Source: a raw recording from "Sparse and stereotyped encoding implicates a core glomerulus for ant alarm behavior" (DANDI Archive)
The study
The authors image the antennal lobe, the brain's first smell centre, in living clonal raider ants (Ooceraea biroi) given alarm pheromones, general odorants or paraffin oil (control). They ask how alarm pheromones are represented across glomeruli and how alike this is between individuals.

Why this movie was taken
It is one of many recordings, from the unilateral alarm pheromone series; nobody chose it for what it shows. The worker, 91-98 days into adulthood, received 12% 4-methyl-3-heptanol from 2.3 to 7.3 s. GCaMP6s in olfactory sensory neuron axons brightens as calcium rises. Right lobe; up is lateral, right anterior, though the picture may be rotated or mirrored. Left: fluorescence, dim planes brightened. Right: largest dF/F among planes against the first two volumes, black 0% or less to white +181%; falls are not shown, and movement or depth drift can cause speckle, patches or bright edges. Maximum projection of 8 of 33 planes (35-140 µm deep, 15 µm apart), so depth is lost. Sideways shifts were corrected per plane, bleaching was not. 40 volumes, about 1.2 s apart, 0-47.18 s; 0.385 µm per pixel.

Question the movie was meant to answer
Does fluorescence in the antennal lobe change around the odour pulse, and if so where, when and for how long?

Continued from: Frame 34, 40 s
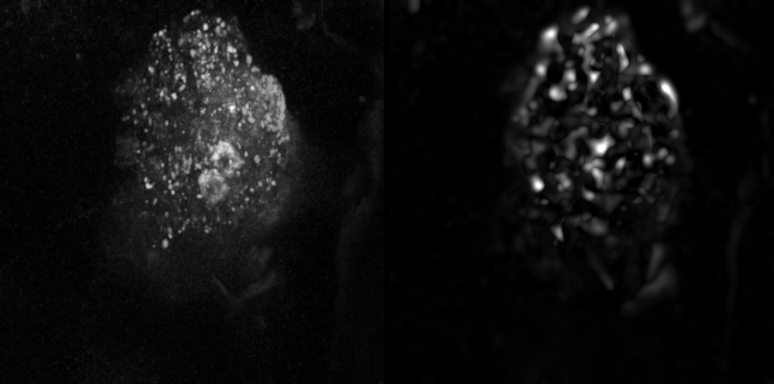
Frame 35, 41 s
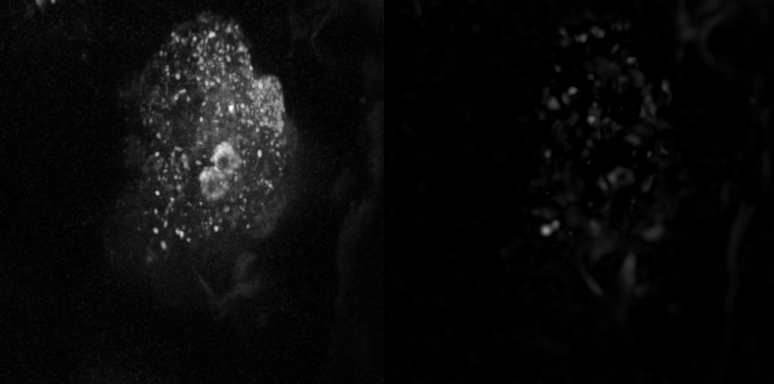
The layer of puncta returns to its baseline place for a fourth time, about 34 s after the valve closed, and dF/F falls lower than in any earlier return. Nearly all of it collapses within one volume, including the patch against the upper central glomerulus and the posterolateral rim. The anterior crescent, which outlasted the returns at 8, 21 and 33 s, shrinks to a faint fragment. Its loss with the rest supports displacement of that margin over sustained calcium in its terminals.

The central glomeruli dim slightly and the textured anterior one barely changes, so the fall in dF/F is not matched by glomeruli sharpening into focus. The small anterior patch drops to about 13% dF/F. Part of that is probably the shared fall, but it had already declined slowly, so little odour-driven calcium seems to remain.

A faint ring lies beside the junction of the central pair. Paired spots over puncta at the posteromedial border brighten, as they did at 33 s, so they probably belong to this position of the layer. Structures outside the lobe still change shape, so surrounding tissue is moving.

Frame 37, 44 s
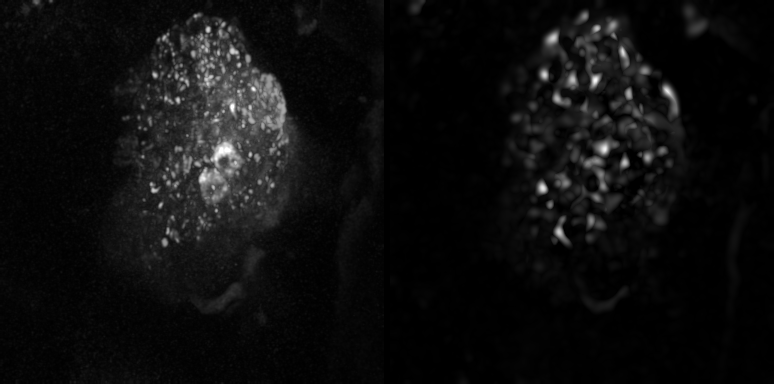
The layer of puncta moves back toward its stepped position, this time one volume later than the softer signal, about 36 s after the valve closed. At 42 s the anterior crescent re-forms and soft dF/F spreads through the lobe, including a rounded anteromedial patch, while the puncta stay in place. Spontaneous calcium entry could produce such soft rises, but structures outside the lobe change shape at the same moment, so deeper neuropil shifting through focus is more likely.

By 44 s the layer has stepped about 4 µm posteriorly and the familiar fragments return, somewhat weaker than before, including the patch against the upper central glomerulus, the posterior spot and the lateral pieces. The anteromedial patch fades and the paired posteromedial spots disappear, so neither shows sustained calcium. Softer signal returning before the fragments also occurred at 10 to 11 s and 34 to 35 s.

The small anterior patch is near 10% dF/F, its lowest since the pulse, so its terminals have probably cleared most of their extra calcium. Fragments surround a dark hole over the lower central glomerulus, so its terminals are not responding together.

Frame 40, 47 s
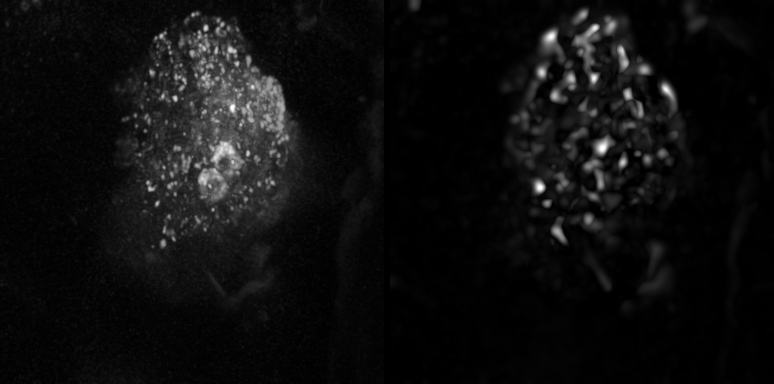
The recording ends about 40 s after the valve closed with the one likely odour response nearly over. The small anterior patch stands near 16% dF/F, against about 60% at 10 to 11 s, having faded gradually through several collapses of the signal around it.

The layer of puncta is stepped and still rocking. At 46 s its offset shrinks slightly, and the patch against the upper central glomerulus, the posterior spot and the anterior crescent weaken by roughly a sixth to a third, then recover at 47 s. A broad, rounded anteromedial rise appears in that volume and is gone in the next, faster than GCaMP6s would usually fade, so deeper neuropil probably passed through focus. A thin rod also appears beyond the medial edge, so surrounding tissue is still moving.

Over the whole recording, most dF/F follows these shifts. The patch does not: it rises during the pulse, peaks a few seconds after it and halves over about 23 s. That fits odour-driven calcium in a small set of terminals, though a slow change in depth is not fully excluded. Other weak or brief responses could be hidden by movement.

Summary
Olfactory sensory neurons carry odour signals from the antenna to glomeruli, where spikes bring calcium into their terminals. GCaMP6s reports this input before projection neurons and local interneurons process it. At 0 s the axons glow at rest, and two central glomeruli are brightest, perhaps through dense innervation, strong expression or high resting calcium. One small patch, toward the anterior side of the lower central glomerulus, behaves like a response: it rises from 5 to 6 s, peaks near 60% dF/F at 10 to 11 s and fades slowly to about 16% at 47 s. Much larger changes hide it. A layer of puncta steps about 5 µm posteriorly at 6 s, back at 8 s, out again at 11 s, and returns briefly at 21, 33 to 34 and 41 to 42 s, while the central glomeruli stay in place. The same strong fragments appear and vanish with every step. Softer anteromedial rises come and go as tissue beyond the medial edge changes shape, probably as neuropil passes through focus. The ant may be moving, but the recording cannot show whether the pheromone caused this.

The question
Probably yes, in one small place. The anterior patch, about 5 µm across, rises from about 14% dF/F at 5 s to 50% at 8 s and 60% at 10 to 11 s, then halves by about 34 s. It survives the collapses at 8, 21 and 33 s, when nearly everything else falls. The same site rose and decayed in a steadier recording of this ant at 3% odour, which argues against chance movement; slow depth drift is not fully excluded. Sparse responses agree with other work, where alarm pheromones activated only a few of roughly 500 glomeruli [PMC11265976]. The rest of the dF/F, including the jumps at 6 and 11 s, follows displacement and says little about odour. A patch on the lower central glomerulus may also respond, but it changes with the steps, and hidden falls and movement could mask others.

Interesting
1. One layer of puncta switches between two positions about 5 µm apart while neighbouring glomeruli stay put. Because each plane was aligned separately, an alignment change in one plane seems likelier than tissue slipping. I am confident of the steps, less of their cause. The uncorrected planes, a structural marker and body video would settle it.

2. The likely response outlasts the 5 s pulse by tens of seconds. Lingering odorant, prolonged firing or slow calcium clearance could each do this. Confidence in the slow decay is moderate, because bleaching and drift add to it. Paraffin oil trials, a measured odour time course and a faster indicator would separate these.

3. The upper central glomerulus has a dark centre in every volume, and also in another recording of this ant. Its sensory terminals may occupy mainly an outer shell, leaving the core to other processes. Confidence in the shape is high, in its meaning low. Finer z-stacks with synaptic and projection-neuron labels would test it.

